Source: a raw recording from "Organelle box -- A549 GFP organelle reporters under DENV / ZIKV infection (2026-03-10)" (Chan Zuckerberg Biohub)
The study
Live A549 human lung adenocarcinoma cells, each well carrying one GFP-tagged organelle marker, were imaged in 3D every 6 h on a spinning-disk confocal in two uninfected wells, a Dengue-infected well and a Zika-infected well.

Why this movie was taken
It is one of 16 Dengue fields (well C3) filmed with this marker, beside 15 Zika fields and 31 uninfected fields, to allow comparison between conditions; it was not chosen for what it shows. Left: GFP-tagged ACTB, marking the actin cytoskeleton, as a maximum projection that may not span the whole cell depth (gamma 0.7; brightest parts can saturate). Right: label-free phase reconstructed from brightfield, one plane. Four frames, at 0, 6, 12 and 18 h after the first; filming began a few hours after virus was added, dose not given. Scale 0.353 µm per pixel. No channel reports which cells are infected. Cells can move, divide or detach unseen between frames. Bleaching, drift and focus are uncorrected. Fields from one well may overlap and are not independent replicates.

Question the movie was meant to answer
Do the ACTB signal, cell shape and cell number change over 18 h in a Dengue-exposed well, and would any change differ from uninfected wells?

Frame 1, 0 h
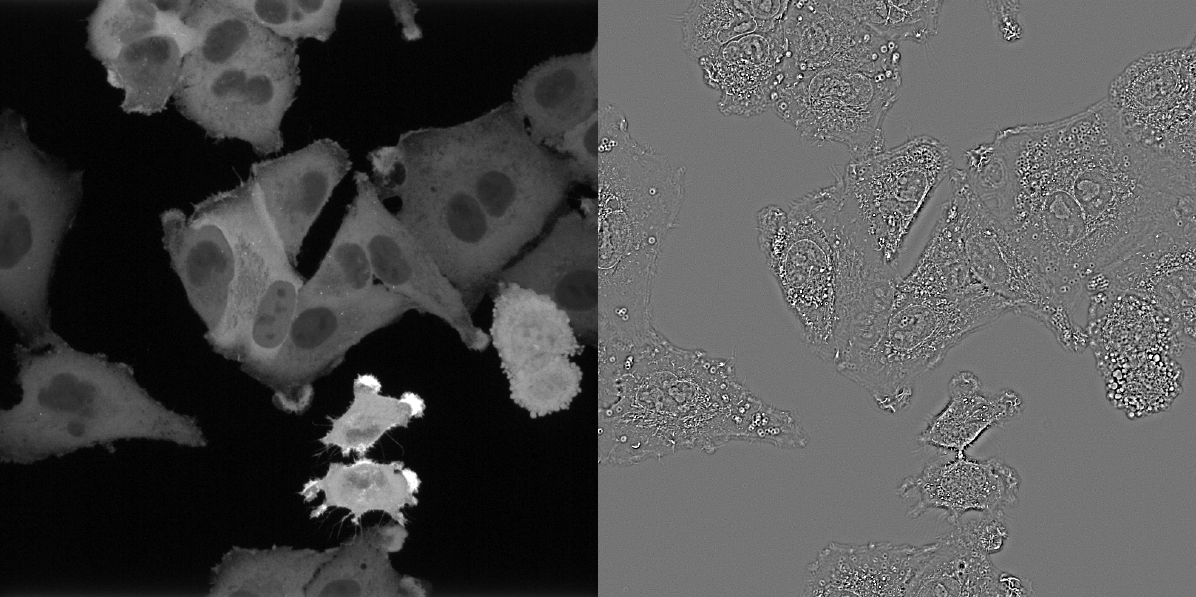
A549 cells are lung epithelial cancer cells that crawl, adhere in loose islands and divide, and all three depend on beta-actin cycling between a soluble monomer pool and filaments. Filaments push out ruffles and filopodia, line the cortex and build the cytokinetic ring. Dengue virus enters by endocytosis and replicates on ER membranes; in other cell systems, infection has been reported to alter actin. The experiment asks whether such changes appear here over 18 h.

At this point most cells are well spread and look healthy. Their GFP-ACTB is largely diffuse in the cytoplasm and weaker in nuclei, as expected when actin is exported from them, with few stress fibres resolved, possibly because the projection misses the cell base. Local assembly shows as small ruffles at a few cell edges.

Two small neighbours have much stronger signal, ruffles facing away from their shared side, thin fibres at their margins, and a narrow phase-dense link between them. They are probably daughters finishing cytokinesis and respreading; their compact shape may contribute to the brightness. Another compact, two-lobed, granular body beside the central island could be rounded cells under stress or poorly attached. Neither state identifies infection, and this frame is only a baseline.

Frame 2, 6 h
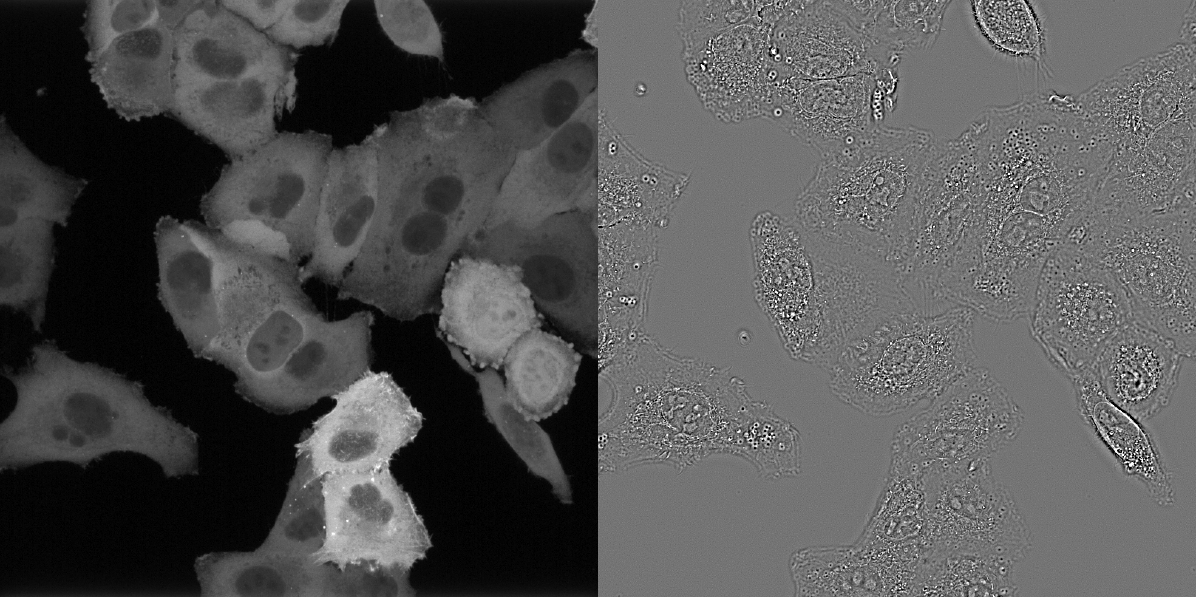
The two presumed daughters have gone from respreading to settled interphase cells, as expected after division. Their large ruffles and long thin protrusions have given way to broad, flat bodies with short spiky edges, fine marginal fibres and ACTB-poor nuclei, one of them lobed. The narrow phase-dense link is no longer evident, but the cells still touch, so abscission cannot be timed. Both remain much brighter than equally flat neighbours, so inherited high GFP-ACTB expression is more likely than compact shape.

The granular body beside the island is now clearly two rounded cells with knobbly surfaces and visible nuclei. The larger looks flatter and less granular in phase, which favours partial reattachment over ongoing death. The central island has closed most of its cleft.

A new internal change begins in about three flat cells of the upper and central islands: beside the nucleus lies a soft-edged patch holding only 0.55 to 0.75 of the ACTB of nearby cytoplasm, where comparable patches in other cells were near 1 at 0 h. Crowded membrane organelles probably displace cytosolic actin there. Dengue builds ER compartments near the nucleus (PMC10754076), but ordinary Golgi or organelle clustering could look the same.

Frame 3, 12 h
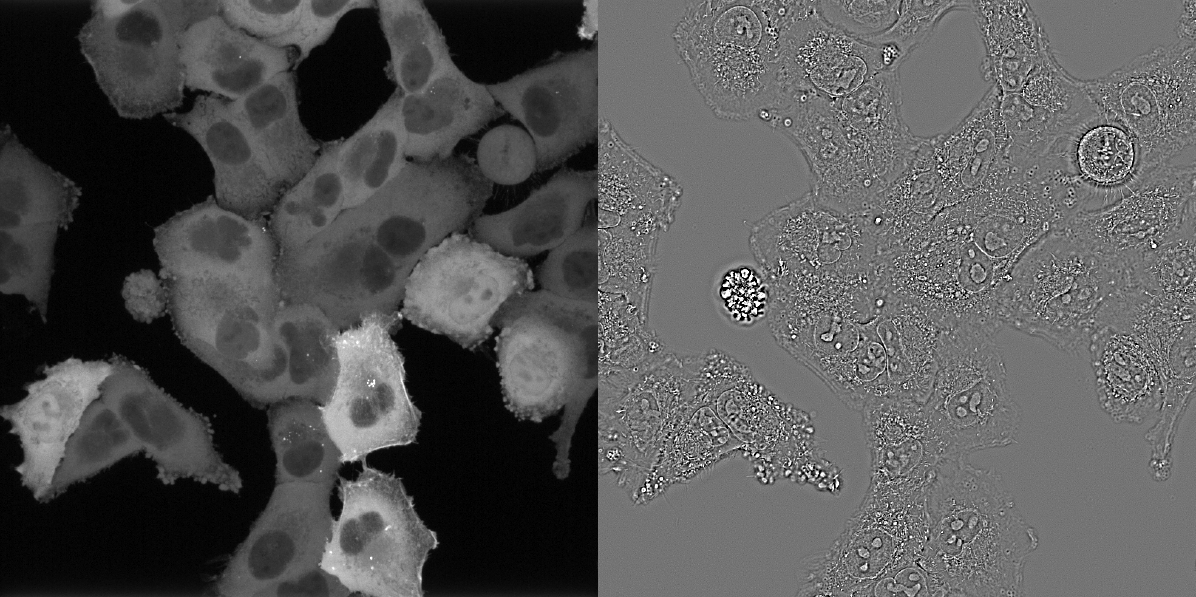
The cells are still crawling and dividing. One in the upper right island has rounded up for mitosis, its aligned chromosomes excluding GFP-ACTB, and retraction fibres tether it to its old footprint. The two bright presumed daughters have pulled apart but stay joined by thin strands. ACTB filaments line their concave free edges, as expected where contractile actin spans separate adhesions. The once-rounded pair has separated and flattened, supporting recovery over death; their nuclei, like that of a bright cell newly seen at the lower left, hold about as much ACTB as the cytoplasm.

The main new change is inside the flat cells. At least eight now have an ACTB-poor patch beside the nucleus, mostly at 0.5 to 0.7 of nearby cytoplasm. In phase these patches are granular and lie outside the nuclear outline, and several nuclei are pressed into crescents against them. Organelles are probably gathering into a crowded mass, perhaps virus-remodelled ER, though no viral or ER marker tests this.

The dim lower-left cells have also raised small round blebs along their margins, where the membrane probably bulges from a weakened or contracting cortex. A small blebbed, granular body beside the central island is probably an apoptotic cell; it may be the compact granular cell seen at that edge at 6 h, but the gap prevents tracking.

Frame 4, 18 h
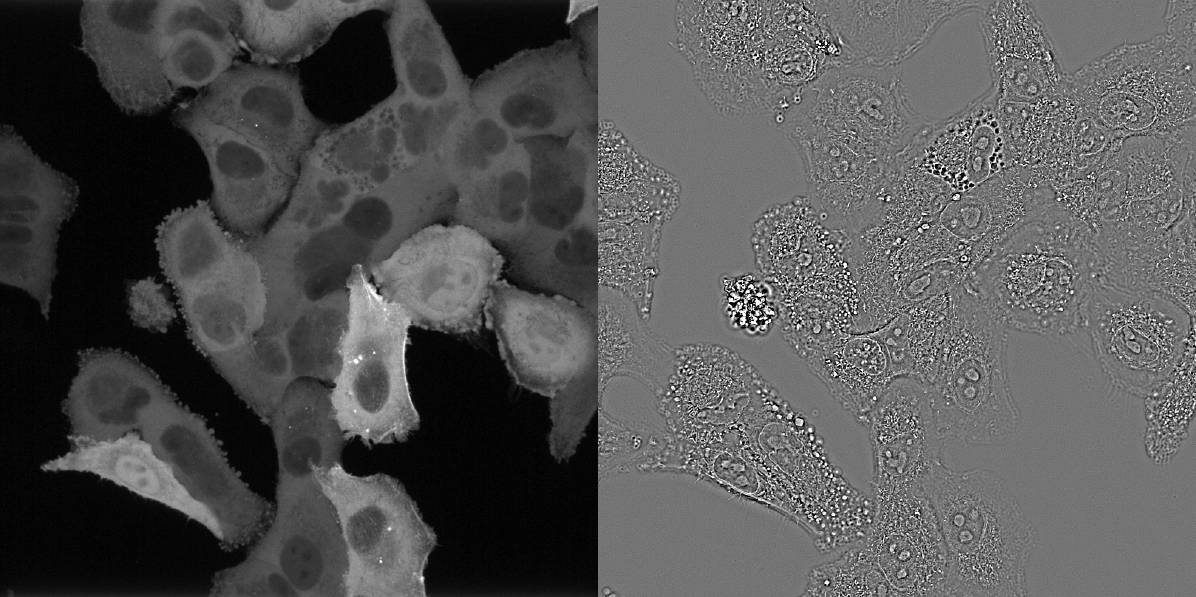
The cells are still moving and dividing, with no field-wide loss of cells or of ACTB signal. The mitotic cell's site now holds flat interphase cells, so it has probably divided, though the split itself fell between frames. The strands joining the two bright presumed daughters are gone, and the upper one has narrowed and extended a pointed process. The bright lower-left cell has become spindle-shaped, and its sharply outlined nucleus slightly exceeds its cytoplasm in ACTB, which favours real nuclear ACTB over overlying cytoplasm.

The ACTB-poor, phase-granular patches beside indented nuclei persist in at least eight cells. Their spread over hours and lasting presence point to a reorganised cell interior more than to a passing fold or overlap. Blebs now also ring the left cells of the central island, beside the ragged, presumed apoptotic body, suggesting a loosened cortex or stress in cells that remain attached.

One central-island cell, which already had such a patch at 12 h, has newly filled with round, ACTB-excluding, phase-dark bodies around its nucleus and patch. They are probably swollen ER-derived or endosomal vacuoles, though lipid droplets are possible. Zika can cause ER-derived vacuoles (PMC6971992), and stress can too. Perinuclear remodelling, vacuoles and blebbing together fit an advancing flavivirus effect, but nothing here shows which cells are infected.

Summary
A549 cells use beta-actin cycling between monomers and filaments to spread, crawl, hold their neighbours and divide. In most cells GFP-ACTB stays diffuse and cytoplasmic, with filaments picked out mainly at edges.

Normal behaviour continues throughout. Two bright probable daughters ruffle at 0 h, flatten by 6 h and are joined only by thin strands at 12 h, gone by 18 h, so abscission cannot be timed. Two rounded granular cells flatten, favouring recovery. A cell in mitosis at 12 h has probably divided by 18 h.

Alongside this, the flat cells change inside. ACTB-poor, phase-granular patches appear beside nuclei in about three cells at 6 h and at least eight by 12 h, persist at 18 h and indent several nuclei. Blebs line some cell margins from 12 h, a probable apoptotic body appears then, and one cell with a patch becomes vacuolated by 18 h.

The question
The movie answers the question partly. ACTB distribution changes locally: the patches hold mostly 0.5 to 0.7 of nearby cytoplasmic ACTB, against about 0.9 to 1.05 beside nuclei at 0 h. Average ACTB intensity in cells changes little (within about 10% of its start), and no actin collapse or general stress-fibre build-up is evident. Shape changes include respreading, blebbing and indented nuclei. Cells cover 48% of the field at 0 h and 62% at 18 h; this argues against large loss but is not a cell count.

Against uninfected wells, three control fields also spread and divided, and their covered area rose (for example 46% to 60%), so those changes are not dengue-specific. Juxtanuclear patches sampled in two of these fields at 18 h were at 0.78 or above; such patches were uncommon in the controls, and no control cell was comparably filled with vacuoles. Two other Dengue fields showed vacuolated cells at 18 h, and some of their cells had patches. Blebs occur in controls too, chiefly on poorly spread cells. The patches and vacuoles are therefore candidate dengue effects, but few fields from single wells, scored by eye without infection status, cannot establish one.

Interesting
1. Juxtanuclear patches. They are probably crowded ER or other organelles displacing cytosolic actin. Flaviviruses, dengue included, concentrate ER in perinuclear replication compartments (PMC10754076), and West Nile and Zika replication vesicles cluster on one side of the nucleus in A549 cells (PMC13288479). Ordinary Golgi clustering or stress could also explain them. Confidence is high that they appear, moderate that they differ from controls, low that they are viral. Test with dsRNA or NS3 staining plus ER and Golgi markers, scored blind in all fields.

2. Vacuolated cell (18 h). Its bodies exclude ACTB and look dark in phase, unlike nucleoli, which favours fluid-filled vacuoles over lipid droplets if focus is comparable. It had a patch before it had vacuoles, so remodelling may precede swelling. ER-derived vacuoles are known in Zika infection (PMC6971992). Test with an ER marker, LAMP1, BODIPY and viral antigen, filmed more often.

3. Nuclear ACTB. The once-rounded pair and bright lower-left cell have nuclei about as ACTB-rich as their cytoplasm, while the bright daughters' nuclei hold about 0.4. Another island nucleus holds about 0.6 already at 0 h, and bright cells in an uninfected field reach 0.6 to 0.7, so partial nuclear retention needs no dengue. Expression alone does not explain the range; importin-9 import and exportin-6 export (PMC6694222) could vary between cells. Confidence is moderate because the projection can add cytoplasm; test in single z-slices.

